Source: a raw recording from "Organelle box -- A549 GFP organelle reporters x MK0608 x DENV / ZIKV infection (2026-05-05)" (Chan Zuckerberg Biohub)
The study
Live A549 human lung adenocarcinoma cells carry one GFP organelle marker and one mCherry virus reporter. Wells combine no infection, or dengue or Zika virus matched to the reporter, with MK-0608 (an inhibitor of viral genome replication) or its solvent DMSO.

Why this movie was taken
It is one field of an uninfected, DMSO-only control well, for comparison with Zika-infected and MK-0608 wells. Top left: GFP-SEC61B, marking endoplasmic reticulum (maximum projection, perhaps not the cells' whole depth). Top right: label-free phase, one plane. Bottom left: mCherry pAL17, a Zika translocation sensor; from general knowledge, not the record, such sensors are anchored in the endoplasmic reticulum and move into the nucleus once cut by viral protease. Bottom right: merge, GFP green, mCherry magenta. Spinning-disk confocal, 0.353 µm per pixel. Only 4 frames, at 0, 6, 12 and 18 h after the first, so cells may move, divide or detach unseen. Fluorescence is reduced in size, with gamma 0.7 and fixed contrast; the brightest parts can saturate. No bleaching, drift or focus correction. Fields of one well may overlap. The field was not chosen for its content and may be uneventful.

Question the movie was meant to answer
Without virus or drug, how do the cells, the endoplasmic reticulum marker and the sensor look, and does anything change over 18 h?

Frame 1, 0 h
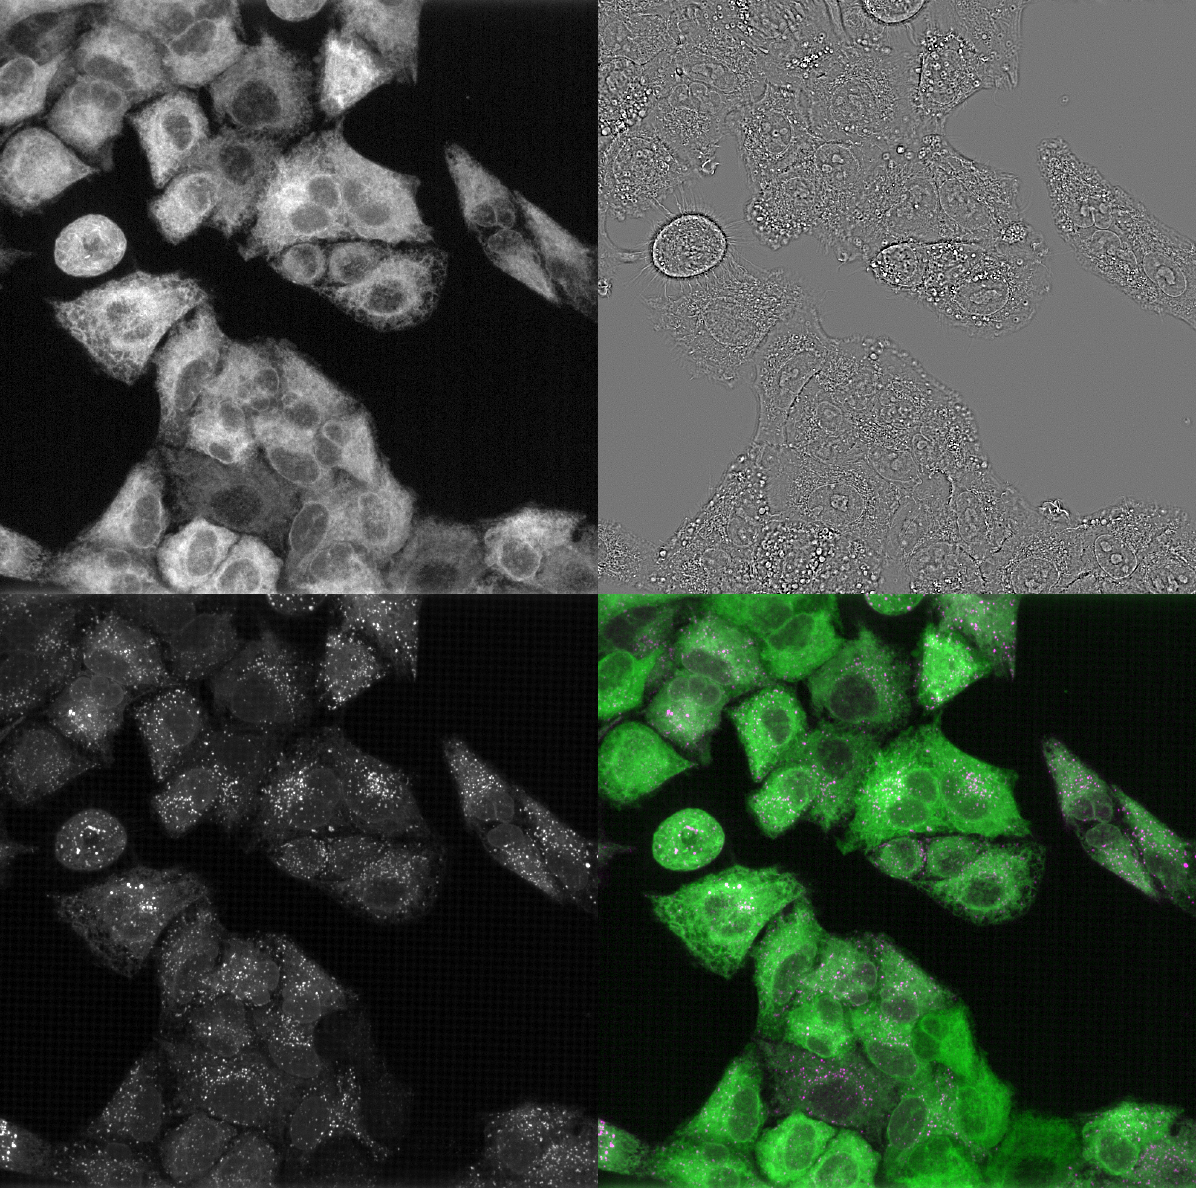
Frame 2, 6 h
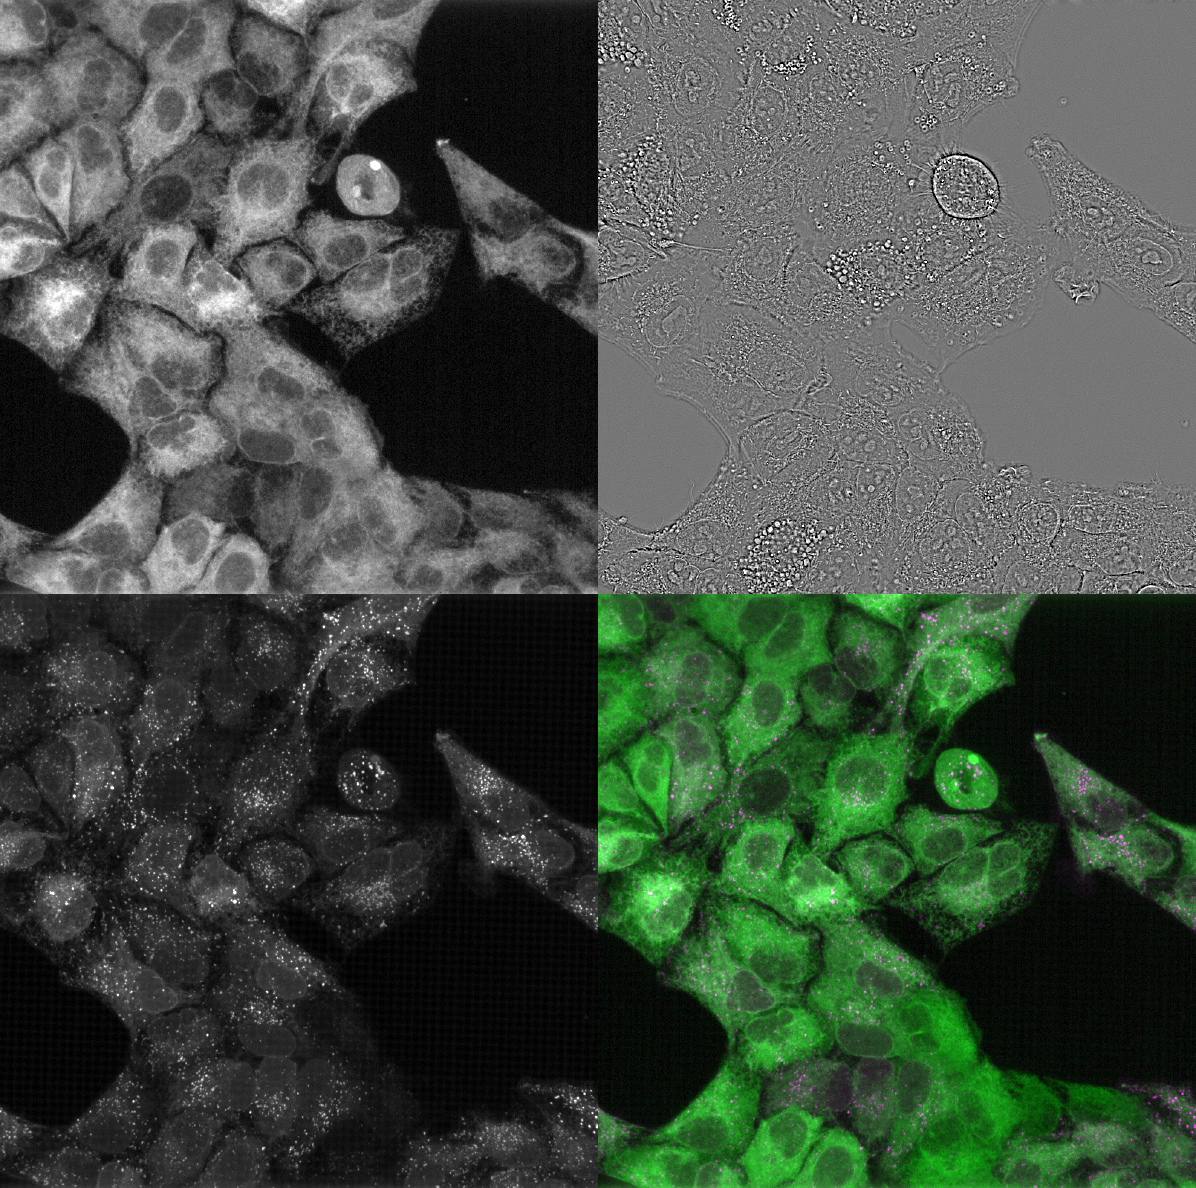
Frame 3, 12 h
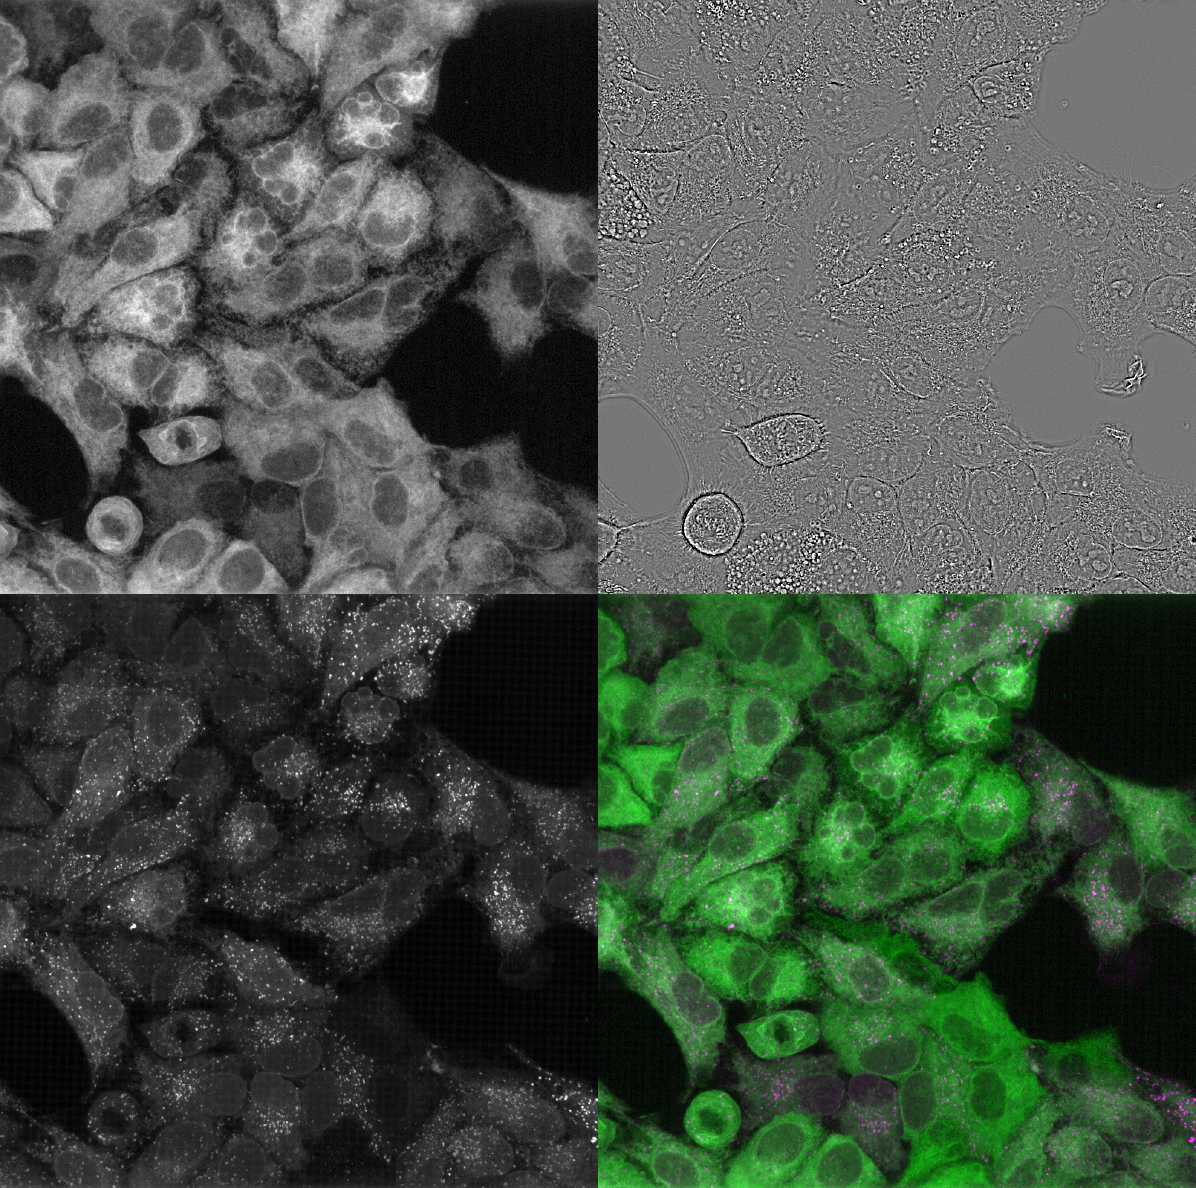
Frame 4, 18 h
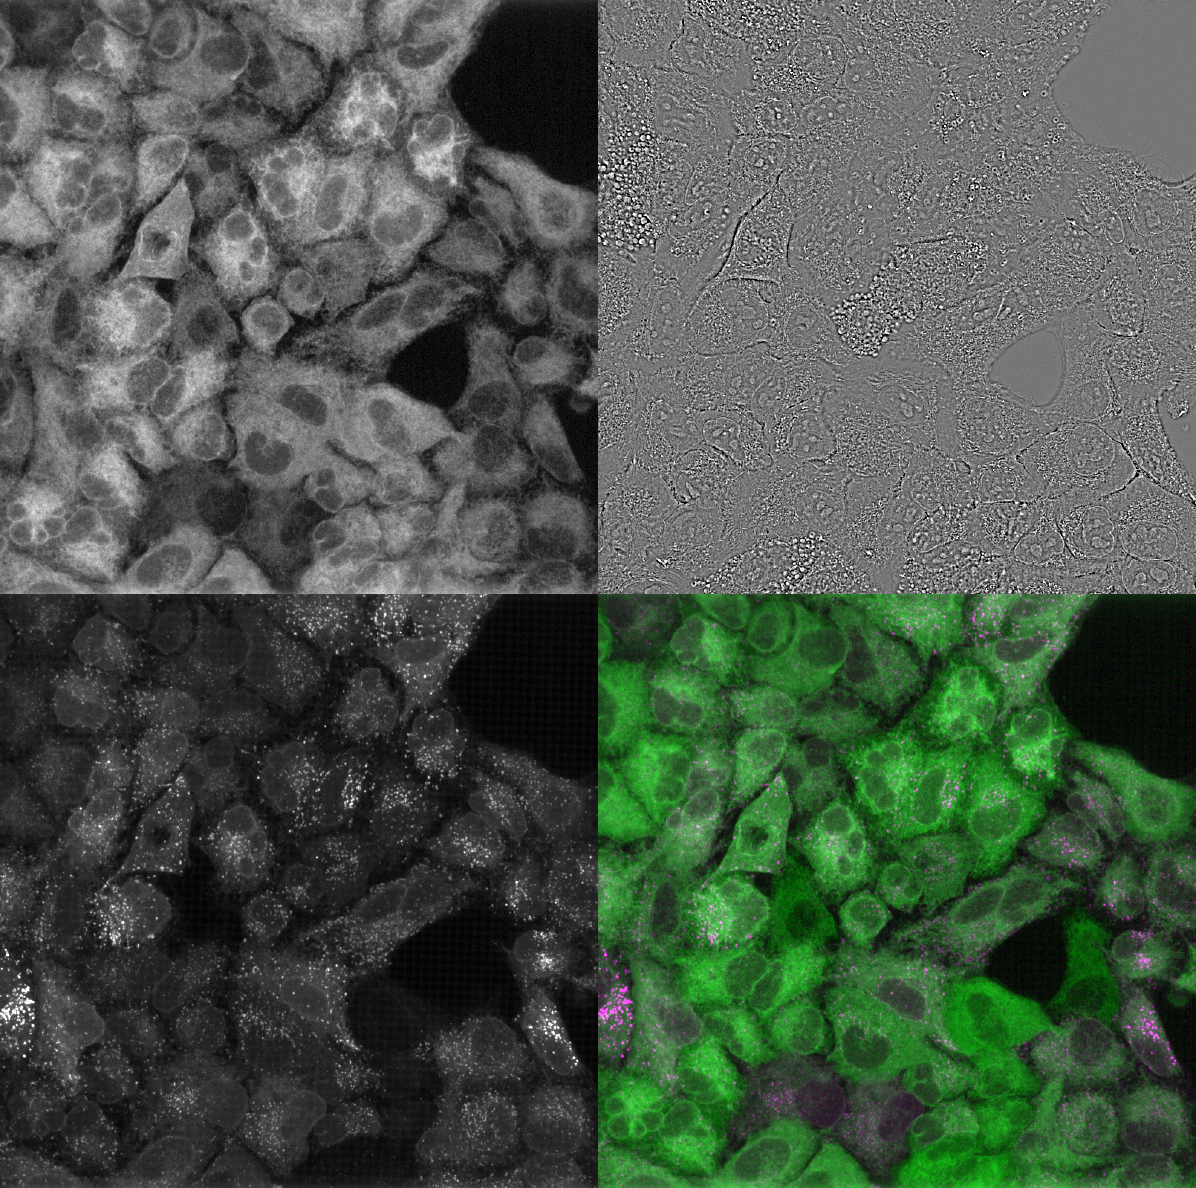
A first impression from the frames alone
Rounded cells may be replaced by single rosette-nucleus cells instead of two daughters. Seen: the 6 h rounded cell at the island edge is gone at 12 h, and rosette cells occupy that neighbourhood. A rosette lies near the former position of the 0 h rounded cell by 12 h. At 18 h a rosette appears in the lower group, not far from one of the rounded cells of 12 h. No obvious daughter pair can be assigned to any of these rounded cells. Inference: some may have left mitosis without cytokinesis, giving one cell with many lobes. This goes beyond the known multilobed shapes by proposing their precursors in this field, but six-hour gaps and cell migration make every match ambiguous.

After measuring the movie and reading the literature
No evidence that rounded cells become rosettes
In these uninfected lung cancer cells, the one rounded dividing cell that could be matched with a checked colour mark was probably followed by two cells without flower-shaped nuclei, and most other rounded cells could not be traced, so the idea that they become single unsplit cells with flower-shaped nuclei has no support here.

First, what is missing: no division is caught, DNA is not shown, and six hours separate frames. Of 10 rounded or condensed cells with a following frame in four scored uninfected fields, one has a control-tested match to two cells, two have weaker two-cell matches and seven are unresolved. Nothing here establishes how rosette nuclei form.

The rounded cells are real and look mitotic, with retraction fibres and an ER-free central zone. Rosette nuclei are also real; their rims appear in mCherry as well as GFP. Maximum projection could still make overlapping nuclei look lobed or paired, and gamma and saturation affect colour values.

The first reader proposed that rounded cells become single rosette cells because they fail to divide. The test that reader suggested was run. Lobed nuclei were closer than smooth ones to an earlier rounded cell at 12 h (p=0.017) but not at 6 h (p=0.53) or 18 h (p=0.15). Restricted to the neighbourhood of the single rounded cell involved, the 12 h effect disappears (p=0.28 to 0.61).

A mark combining the mCherry/GFP ratio with coarse mCherry spots re-identified the same cell in the top three for 13 or 16 of 17 controls. By this mark, the two nearest of 32 cells to the 6 h rounded cell are adjacent non-rosette cells, one smooth and one kidney-shaped. This favours division. It is not proof: same-cell ratios drift by up to 0.51, spots alone favour a rosette about equally, one rosette equals a candidate in ratio at one radius, the GFP bodies are not recovered, and two non-rosettes would lead the 11 local cells by chance 27% of the time.

Other fields are mixed. In E_3_14 a dim condensed cell is followed by two smooth-nucleus cells of similar ratio, but another neighbour matches equally. In E_2_6 one cell has two daughters by position, while colour fits neighbours better; a second is untraced. In E_2_8 a rosette occupies the place of an earlier prophase-like cell, which fits the first reader's idea, although a possible sister lies beside it. Lobed nuclei were not significantly paired.

I therefore judge ordinary division amid a background of lobed nuclei about 65% likely for most of these 10 cells, and single-rosette exit about 10%. Causes are untested. The nearest opened paper, PMC13672370, already shows slippage producing deformed nuclei; nothing new remains beyond an untraced suggestion. The record reports nothing on this and has no paper. Imaging a DNA label every few minutes would decide.

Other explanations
(1) Slippage or failed cytokinesis giving one rosette cell, as the main route: about 10%. For: 12 h distance p=0.017 field-wide; the E_2_8 rosette in place of a prophase-like cell. Against: local distance p=0.28 to 0.61 and the 6 h cell's two best matches are non-rosettes. Single cases are not excluded.
(2) Rounded cells divide into two cells that both have lobed nuclei, as the main route: about 20%. For: E_2_8, four lobed cells (two with only two lobes) near two earlier mitotic-type cells; E_2_7, a bilobed spread cell followed by two lobed cells; touching lobed cells at 18 h in main. Against: lobed pairing not significant; colour match of the E_2_7 pair (0.44, 0.30) is no better than neighbours (0.15, 0.33, 0.33); no rounded mother seen in E_2_7.
(3) Rounded cells died or detached: about 5%. For: they disappear. Against: no obvious debris or blebbing at those sites.
(4) Projection overlap makes rosettes: unlikely for the shapes, since rims also appear in mCherry, but it may turn overlapping nuclei into apparent lobes or pairs.
(5) SEC61B-GFP expression or light causes lobing: untested, no unlabelled or unexposed control.

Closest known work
PMC13672370 (opened by keyword passages), nearest: mitotic slippage gives single cells with strongly deformed nuclei, followed live with mCherry-H2B in RPE-1; cytokinesis failure and endoreplication do not. Same: the proposed route from mitosis to one cell with a deformed nucleus. Differs: induced, with DNA label; here that route is not shown. Nothing new is left beyond an untraced suggestion in A549.
PMC9066052 (opened by keyword passages): in GFP-Sec61beta RPE-1 cells, ER-wrapped misaligned chromosomes lead to missegregation and micronuclei. Same: ER marker and abnormal nuclei after mitosis. Differs: induced misalignment, micronuclei.
PMC4562906 (abstract only): multinucleate senescent cells originate mostly from failed mitosis and slippage; fibroblasts with oncogene.
PMC7502055 (abstract only): most etoposide-induced micronuclei in HeLa persist.
PMC13761373 (abstract only): nuclear blebs typically form within 12 h of mitotic exit.

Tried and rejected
Field-wide distance test: 1 of 3 intervals below 0.05, lost in local tests. Lobed-to-lobed pairing: not significant. Colour ratio alone: drifts up to 0.51 in the same cell and was undecided or adverse in E_2_6, E_2_7 and E_3_14. Spots alone: a rosette ranks 1st or 2nd. My first draft's statements that colour balance is stable per cell, that four cells in E_2_8 were multilobed, and that a main 12 h pair had assignable daughters were too strong and are withdrawn. Not possible: blind scoring by a second person, division timing, DNA content, total GFP conservation from a maximum projection.

